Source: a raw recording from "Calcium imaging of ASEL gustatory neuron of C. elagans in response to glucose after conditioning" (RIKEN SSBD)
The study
Adult C. elegans expressing the FRET calcium indicator YC2.60 in the taste neuron ASEL were fed overnight on NaCl-free plates with 100 mM glucose (conditioned) or without it (naive), then imaged in a microfluidic device while glucose at the nose was stepped. Groups are naive wild type (control), conditioned wild type and conditioned unc-13(e51), a synaptic transmission mutant.

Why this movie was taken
It is one of several recordings made to compare these groups; this one is a conditioned wild-type worm, showing the head. The three panels show the same field: CFP (left), YFP (middle, same grey scale, gamma 0.65) and YFP/CFP ratio (right), from blue (1.8 or less, lower calcium) to red (5.8 or more, higher calcium), with brightness following total fluorescence. Colour at dim edges or in autofluorescent tissue is not a calcium readout. 241 frames, about 0.544 s apart, 0 to about 131 s; 0.4 µm per pixel (archive value). Glucose starts at 15 mM, drops to 0 mM at about frame 101 (54 s) and returns to 15 mM at about frame 201 (109 s); switch frames are inferred from the protocol. Images are background-subtracted and smoothed, without motion, bleaching or bleed-through correction; movement and focus also change brightness.

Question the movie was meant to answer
Does the YFP/CFP ratio in ASEL change when glucose is removed or returned in a conditioned wild-type worm, and if so, when and in which direction?

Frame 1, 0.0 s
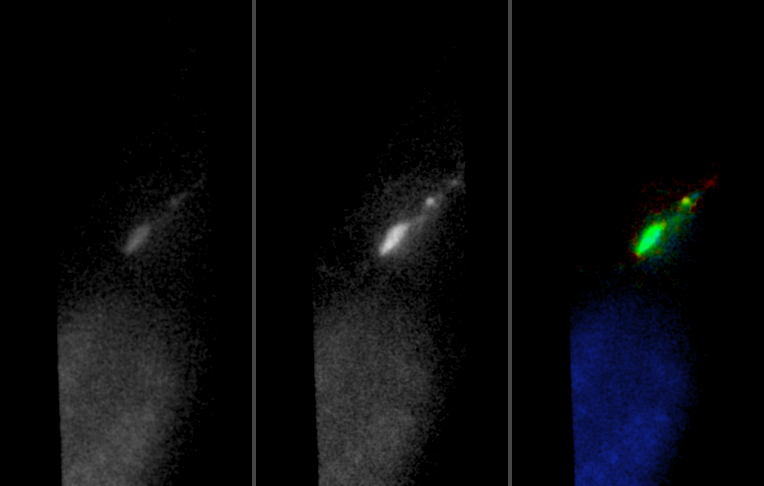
ASEL is the left member of the ASE pair of taste neurons. Its cell body lies near the nerve ring, with a dendrite reaching the nose and an axon contacting interneurons in the ring. In earlier work on salt, ASEL depolarises when NaCl rises, through cGMP signalling and TAX-2/TAX-4 channels, and calcium then enters. Here YC2.60 reports that calcium: binding brings its CFP and YFP closer together, so FRET lifts YFP and lowers CFP. The experiment asks whether overnight glucose without salt changes how ASEL reads a glucose step; the unc-13 group tests whether any response depends on synaptic input.

At this moment the nose should be in 15 mM glucose, the baseline before removal. The spindle-shaped ASEL soma is brighter in YFP than in CFP, and its ratio is fairly uniform and mid-scale, so the sensor is neither at its floor nor near the top of the displayed range. One frame cannot show whether this is true rest or sustained activity. A thin process, probably the dendrite, leaves the soma with a bead along it; its mixed ratio is too dim to trust. The broad low-ratio mass is probably autofluorescent intestine, which would put the nose beyond the soma on the opposite side.

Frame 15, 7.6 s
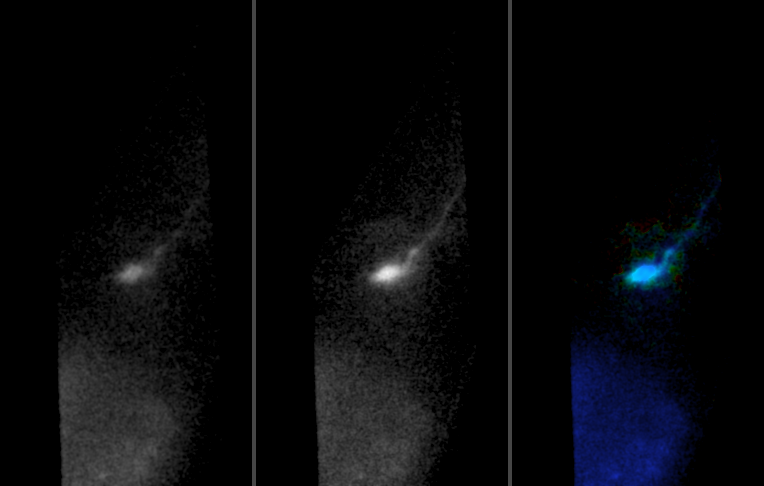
ASEL's calcium is probably falling while glucose is still at 15 mM, so this decline is not a response to removal. The soma's ratio starts down within the first second or two and keeps sliding, from about 3.5 to 3.1 by 4.4 s and 2.5 by 7.6 s. CFP brightens much more than YFP, as expected if YC2.60 loses calcium and FRET weakens, with focus perhaps lifting both channels. Simple YFP bleaching fits poorly, because YFP does not dim.

The first frame therefore did not show a settled baseline. ASEL may be recovering from earlier activation, perhaps by loading, the start of illumination or previous glucose exposure, or it may fluctuate spontaneously; pumps and exchangers would then clear the calcium. The head also shifts backward and the soma tilts, so motion may contribute to the ratio change. The process now runs continuously toward the presumed nose, strengthening its identification as the dendrite.

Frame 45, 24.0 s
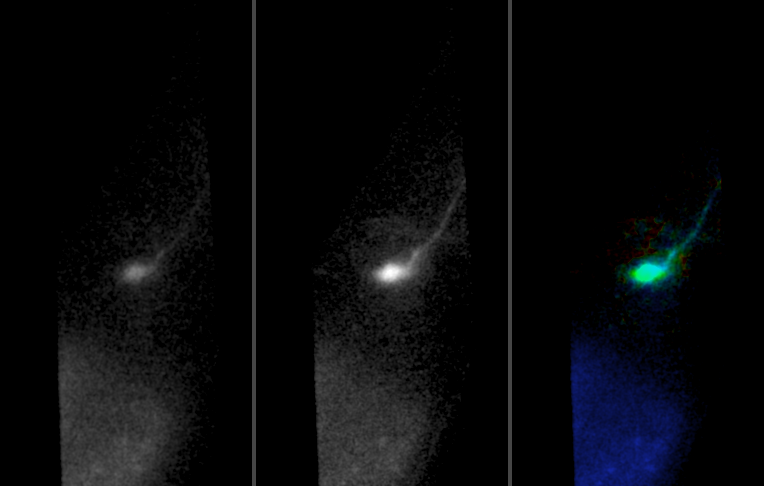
ASEL's calcium is probably rising again while glucose remains at 15 mM, about 30 s before removal. The soma's ratio stays low through 10.4 s, starts to recover by 13.1 s, reaches a clearly higher level at 15.8 s, dips at 18.6 s and climbs again by 24.0 s. Compared with 7.6 s, YFP is brighter while CFP is slightly dimmer, the opposing change expected when YC2.60 binds calcium. The soma has also returned almost to its 7.6 s position, so position alone does not explain the higher ratio, although tilt and focus still could contribute. The presumed intestine keeps its low ratio, arguing against a field-wide optical change.

This rebound weakens my suggestion of simple recovery from earlier activation; a fluctuating baseline now fits better. Intrinsic depolarisation opening calcium channels, or synaptic input, could drive it, but this recording cannot separate them. Any response to removal must stand out from these swings.

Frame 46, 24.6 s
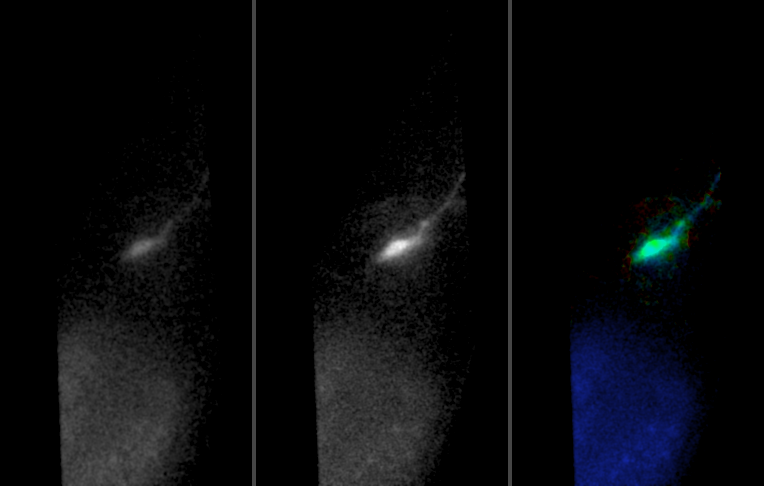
The worm has moved its head within one frame, while ASEL's calcium shows no clear change. The soma slides about 10 µm toward the presumed nose and tilts to line up more with its dendrite, and the presumed intestine moves the same way but less. Body-wall muscle contraction is the likely cause, since an adult in the chip is confined but can still push and bend; a push from fluid flow is possible. The dendrite bends with the tissue, and the bead near its base, visible before the push as well, moves with it, so it is probably a stable swelling or bend in the process.

The soma dims in both CFP and YFP, which fits a focus change or motion smear rather than FRET. Its average ratio stays close to the 24.0 s level; the new split between a higher-ratio upper edge and a lower-ratio core probably reflects movement or tilt, not a calcium gradient inside the cell. A shift this large with so little net ratio change makes displacement alone a weaker explanation for the earlier swings, though it does not exclude focus effects.

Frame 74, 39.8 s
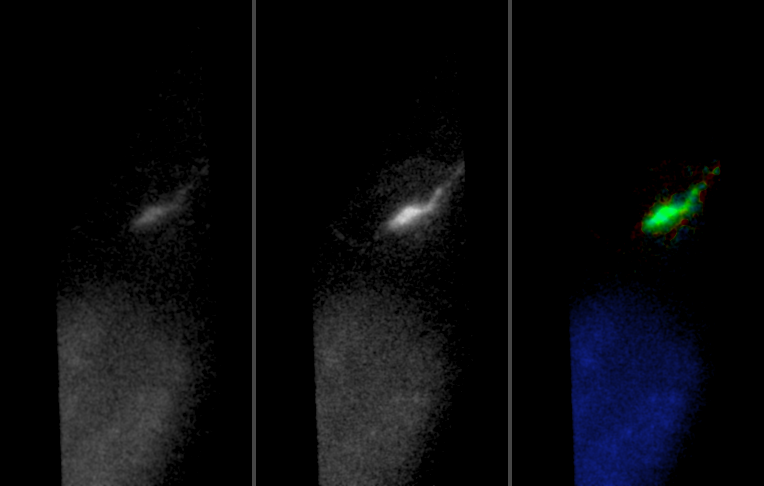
ASEL's calcium probably keeps fluctuating under constant 15 mM glucose and ends this interval above its 24.6 s level, still about 14 s before removal. The soma's ratio rises by 27.3 s, falls back at 29.5 s, reaches the highest level so far at 32.2 s, drops by 34.9 s and then recovers partly by 39.8 s. Between 32.2 and 37.1 s the soma hardly moves while its ratio clearly falls, which strengthens the case that displacement alone does not drive the swings. The presumed intestine's ratio stays low and steady throughout.

Brief bouts of calcium entry followed by clearance could produce this, though the cause remains a guess, and small tilts or focus shifts may contribute. The head also creeps toward the presumed nose; by 39.8 s the soma looks broader and softer and CFP is dimmer, so part of the final ratio may be optical. A removal response would now have to stand out from a raised, unsteady baseline.

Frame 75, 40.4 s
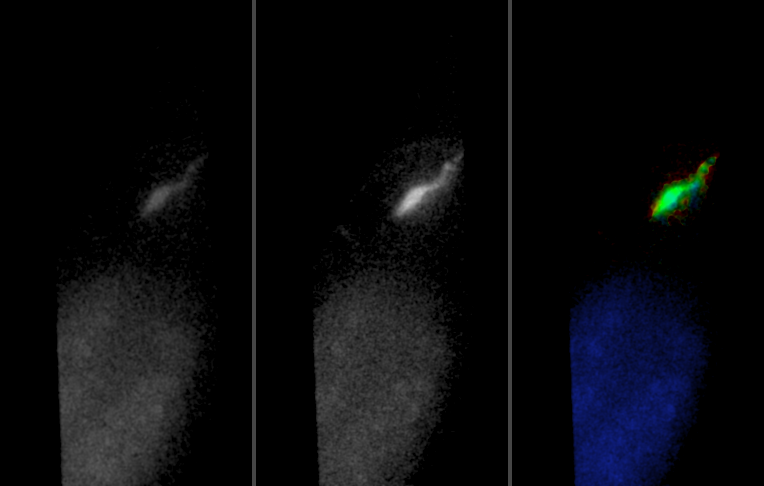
The worm pushes its head forward again within one frame, while ASEL's calcium stays about the same. The soma jumps toward the presumed nose and tilts more steeply, and the front of the presumed intestine advances with it, so the tissue is moving as a whole rather than the neuron moving within it. Body-wall muscle contraction remains the likeliest cause. Glucose removal is still about 14 s away, so this movement is not a response to it.

The soma's core keeps nearly the same mid-scale ratio although YFP dims and the cell looks narrower, which suggests a change of tilt or focus rather than of FRET. The higher ratio along one flank and the lower patches on the other probably come from motion between the channels, not from calcium differences inside the cell. Because the ratio survives this change in shape and position, the raised level at 39.8 s looks less like an optical artefact, though one frame cannot settle that.

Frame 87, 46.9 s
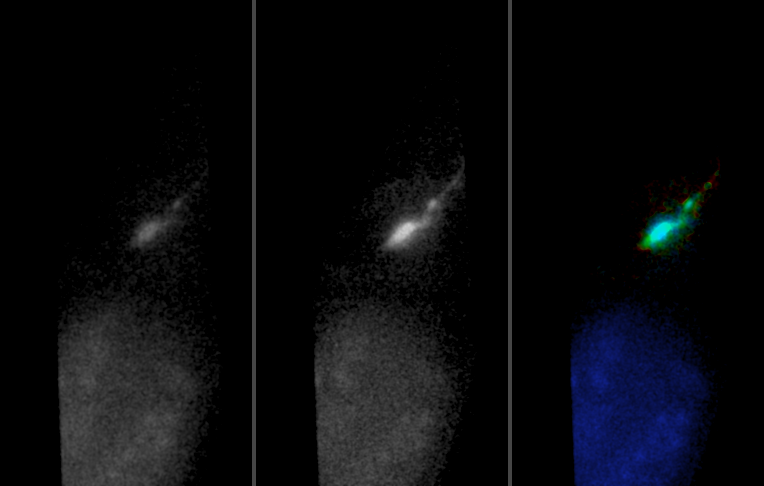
ASEL's ratio keeps fluctuating in 15 mM glucose and ends lower than at 40.4 s, about 7 s before removal, so it still has no settled baseline. The soma's ratio drops by 41.5 s, stays low through 43.7 s, rebounds at 44.8 s and falls again by 46.9 s. YFP in the core remains strong at the end, so simple sensor bleaching is unlikely. Brief calcium entry followed by clearance could explain this.

The worm also draws its head back, carrying the soma and the presumed intestine away from the nose, probably by relaxing or contracting body-wall muscle. Backward shifts accompany both the drop at 41.5 s and the rise at 44.8 s, so displacement has no consistent effect on the ratio. However, YC2.60 binds calcium tightly and probably releases it slowly, so tilt or focus may exaggerate the abrupt first drop. I gave the raised level at 39.8–40.4 s too much weight: it did not last. A removal response should outlast these few-second swings to be convincing.

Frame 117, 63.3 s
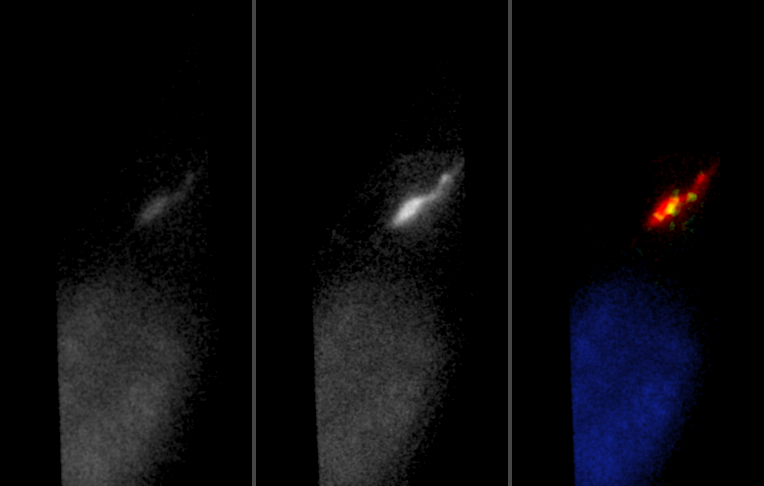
ASEL's calcium rises strongly at glucose removal and stays high, the first change here that looks like a stimulus response. The soma's ratio hovers near 3 until 49.7 s and sinks to about 2.5 by 52.4 s. It begins to climb at the inferred switch itself (54.6 s), passes 4 by 55.1 s and nears the top of the scale by 56.8 s. It dips at 60.6 s but is high again at 62.8 to 63.3 s, so the rise outlasts and exceeds the baseline swings. YFP jumps by about half while CFP falls by nearly a third, the opposing change expected when YC2.60 binds calcium.

The worm pulls its head back about 6 µm at 55.1 s, but most of the rise continues while the soma then lies still, and the presumed intestine's ratio stays low, so displacement or a field-wide optical change explains this poorly. A further retreat at about 61 s accompanies the dip, and the head pushes forward by 63.3 s.

Removal probably depolarises ASEL and opens calcium channels, making this an off-response to glucose, unlike its known on-response to salt. Glucose sensing, altered osmolarity or flow could be the trigger; a spontaneous surge is unlikely, because other worms given the same step, naive ones included, also rise within a second or two of the switch. An unc-13 worm rises too, so fast synaptic input is probably not required, though peptides and gap junctions remain possible.

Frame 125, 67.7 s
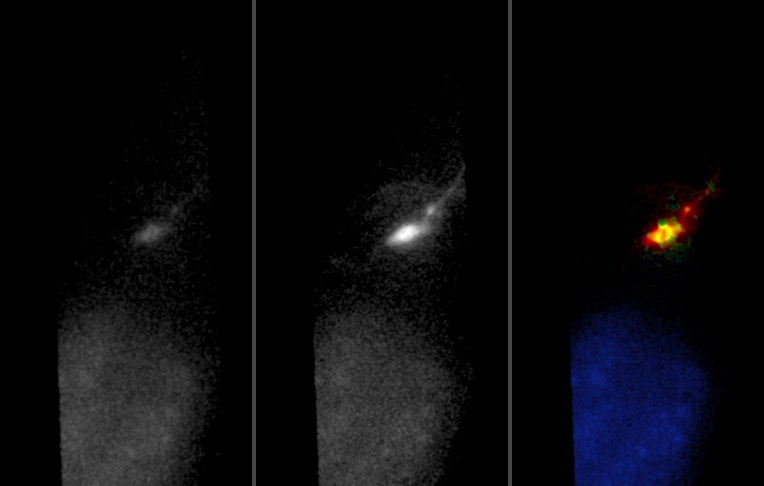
ASEL's calcium stays high for at least 11 s after the inferred glucose removal, then may begin to ease. The soma's ratio remains near the top of the scale from 63.3 to 66.0 s, with only patchy variation, while the head first edges forward and the soma tilts more steeply. This supports a sustained off-response rather than another few-second baseline swing. Calcium channels probably stay open long enough for entry to keep pace with clearance; slow calcium release by YC2.60 is a weaker explanation, because the sensor's ratio fell within about 2 s during the earlier baseline swings.

Between 66.0 and 67.1 s the worm pulls its head back, probably by body-wall muscle action, and the soma and presumed intestine retreat together. The soma's ratio drops to a moderately high level at the same time and stays there at 67.7 s. Because the soma also rotates and both CFP and YFP brighten, tilt or focus could account for part of this drop. Partial calcium clearance is possible, but ASEL has not clearly returned to its pre-removal range.

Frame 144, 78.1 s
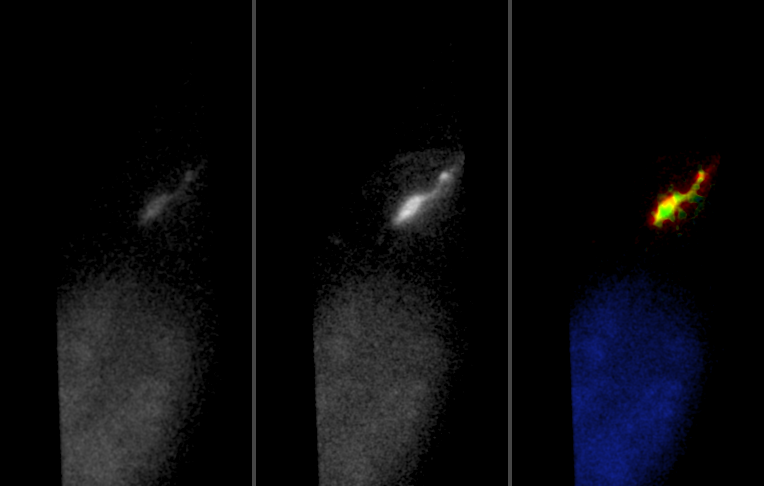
ASEL's calcium stays high until at least 74.8 s, about 20 s after the inferred glucose removal, then probably begins to fall. The soma's ratio climbs back by 68.8 s and holds a high level, with only frame-to-frame flicker, through 74.8 s; it then drops to an appreciably lower, mid-to-high level by 77.0 to 78.1 s. The lower level at 67.7 s was therefore a dip, not the start of a lasting decline.

The presumed intestine's ratio stays low throughout, so no field-wide optical change is involved. The brief high at 74.8 s lasts one frame and is too short to read as a burst of calcium entry; the sustained level is the biological signal, and it fits calcium entry that keeps pace with clearance. The later fall could mean that channels are closing or adapting while pumps clear calcium. However, YFP dims by 78.1 s without a clear CFP gain, and the head has crept toward the nose with the soma tilting more steeply, so focus may contribute. Recovery is not established yet.

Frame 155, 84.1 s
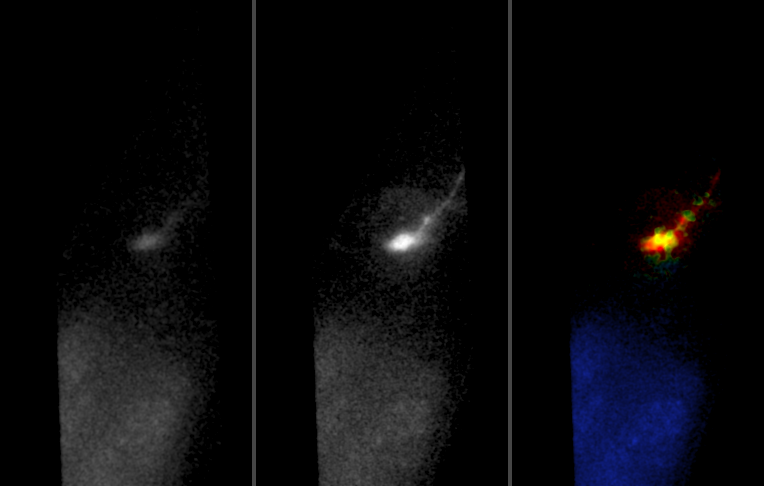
ASEL's calcium probably stays elevated about 30 s after the inferred glucose removal; the fall before 78.1 s does not develop into recovery. The soma's ratio returns to a high level in the very next frame and holds it until 79.7 s, dips again to about 4.5 near 81.3 s, then recovers steadily to about 5.1 by 84.1 s, still short of the earlier peaks. Even the dip stays far above the level just before removal. Continued calcium entry, roughly balanced by pumps and exchangers, could hold this plateau, with modest fluctuations on top.

The worm meanwhile draws its head back, gradually and then by a step at 84.1 s, probably through body-wall muscle action: the soma and the front of the presumed intestine retreat together, and the soma turns more across the head. A longer stretch of dendrite becomes visible simply because the retreat brings more of it into view, and its bead remains in place near the soma. Because the late ratio rise accompanies this rotation, focus may contribute. The differing ratios along the soma's edges and dendrite are too dim and motion-sensitive to indicate local calcium.

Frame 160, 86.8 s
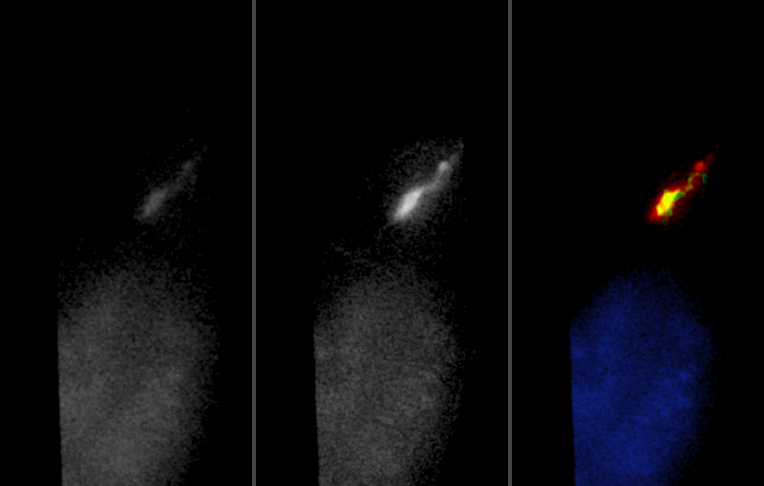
ASEL's calcium shows no clear net change and probably stays elevated about 32 s after the inferred glucose removal. The soma keeps a moderately high ratio, with a slight rise around 85.7 s that is gone by 86.8 s and is little larger than neighbouring-frame flicker. Continued calcium entry balanced by clearance still fits.

The worm meanwhile pushes its head forward, slowly until 85.7 s and then faster, probably by body-wall muscle contraction. The soma and the front of the presumed intestine advance together, and the soma swings from lying across the head to lining up with its dendrite. The bead on the dendrite, about 13 µm from the soma's centre at 84.1 s, now lies about 20 µm away, so the segment between them bends or turns into the image plane as the head advances rather than slackening. Because the ratio survives this rotation, tilt alone looks less likely to have produced the earlier raised level.

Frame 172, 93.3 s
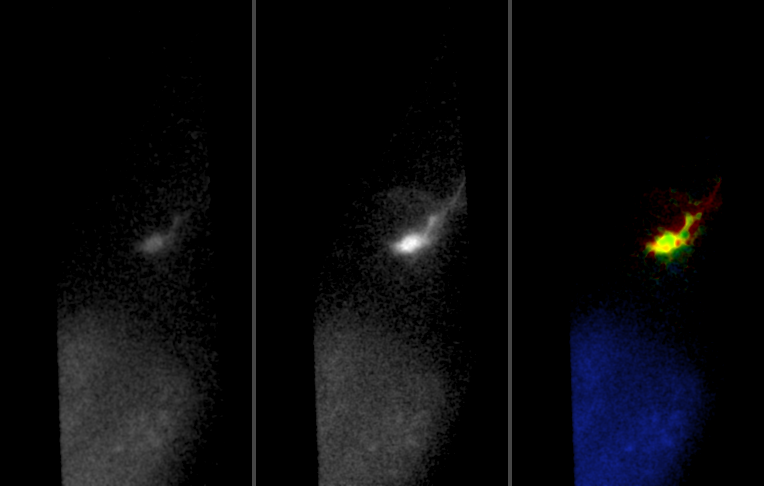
ASEL's calcium wavers but stays raised about 39 s after the inferred glucose removal, with no recovery yet. The soma's ratio holds near 5 at 87.9 s, rises to a brief high around 90.1 s, wavers around 5 through 92.8 s and ends at 93.3 s a little below its 86.8 s level. YFP stays bright in the core, so sensor bleaching is an unlikely cause of the final drop. Calcium entry may fluctuate, but one lower frame is no larger than earlier dips that reversed, so it is not evidence that channels are adapting.

The worm draws its head back slowly, then by about 6 µm in the last frame, probably by body-wall muscle action. The soma and presumed intestine retreat together while the soma swings across the head, and the retreat brings more of the dendrite into view. Because the lowest ratio coincides with the fastest movement and both CFP and YFP brighten, tilt or focus may contribute. Glucose should not return for another 16 s, so this dip would not be a response to its return.

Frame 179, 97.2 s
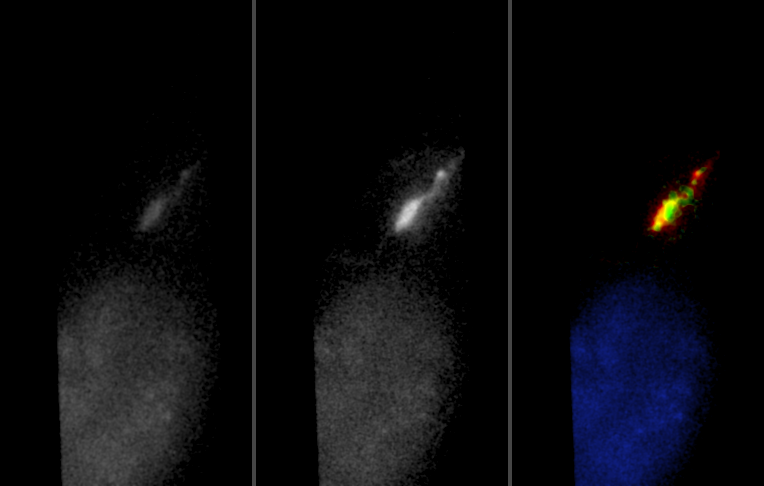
ASEL's calcium remains elevated about 43 s after the inferred glucose removal. The dip at 93.3 s does not begin a steady decline: the soma's ratio is back near 5 one frame later, stays there through 96.1 s, and changes by no more than flicker at 97.2 s. Averaged over the flicker, though, the level has slid slowly, from about 5.4 in the first seconds after removal to about 5 now, so a slight easing of calcium entry may lie beneath the plateau.

The worm holds its head fairly still until 96.1 s, then pushes it forward about 9 µm in two frames, probably with body-wall muscle. The soma and presumed intestine advance together, and the soma turns into line with its dendrite. The ratio barely responds to this push, which again argues that displacement alone does not set it. The bead keeps its place on the dendrite through this push as through earlier ones, making it a stable landmark on the process rather than a new swelling. Glucose should return in about 12 s.

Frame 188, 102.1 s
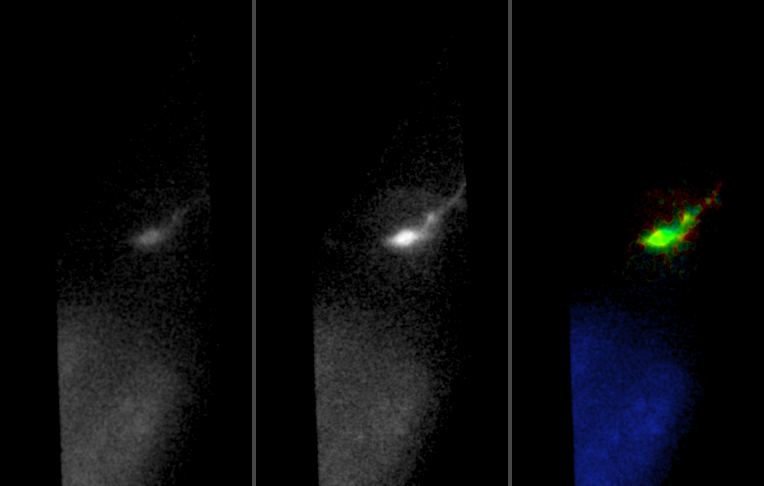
ASEL's calcium is probably easing about 48 s after the inferred glucose removal, and more convincingly than at 93.3 s. The soma's ratio recovers to a moderately high level by 99.3 s, then steps down through 100.4 and 101.5 s to near mid-scale at 102.1 s. The first part of this fall comes while the soma barely moves, so motion explains it poorly. The core stays bright in YFP while CFP becomes somewhat brighter, as expected if YC2.60 is losing calcium, and bleaching is an unlikely cause. Channels may be closing or adapting, letting pumps and exchangers gain ground.

The last step is less secure: within that one frame the worm pulls its head back, probably with body-wall muscle, and the soma turns across the head, so tilt or focus may deepen the drop. Earlier dips also reversed. Glucose should not return for another 7 s, so this decline is not a response to its return, but it leaves an unsteady level from which to judge one.

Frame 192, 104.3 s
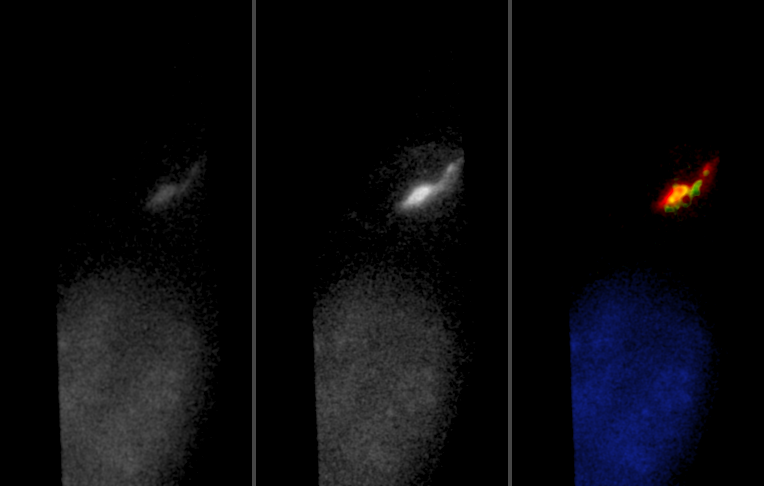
ASEL's calcium probably rises again about 50 s after the inferred glucose removal, so the decline I favoured at 102.1 s reversed and was not recovery. The soma's ratio climbs from near mid-scale in each successive frame, first at 102.6 s while the cell barely moves, and its core ends high at 104.3 s. Renewed channel opening could let calcium entry outpace clearance again, which fits a fluctuating but prolonged off-response. Glucose should not return for another 5 s, so its return is an unlikely trigger.

The worm also pushes its head forward, fastest at the end, probably with body-wall muscle: the soma and presumed intestine advance together and the soma tilts toward its dendrite. YFP softens and dims along with CFP, so focus may exaggerate the last step, and the high and low flanks probably reflect motion between channels. Yet the forward pushes at 86.8 and 97.2 s brought no rise in ratio, so movement alone explains this one poorly.

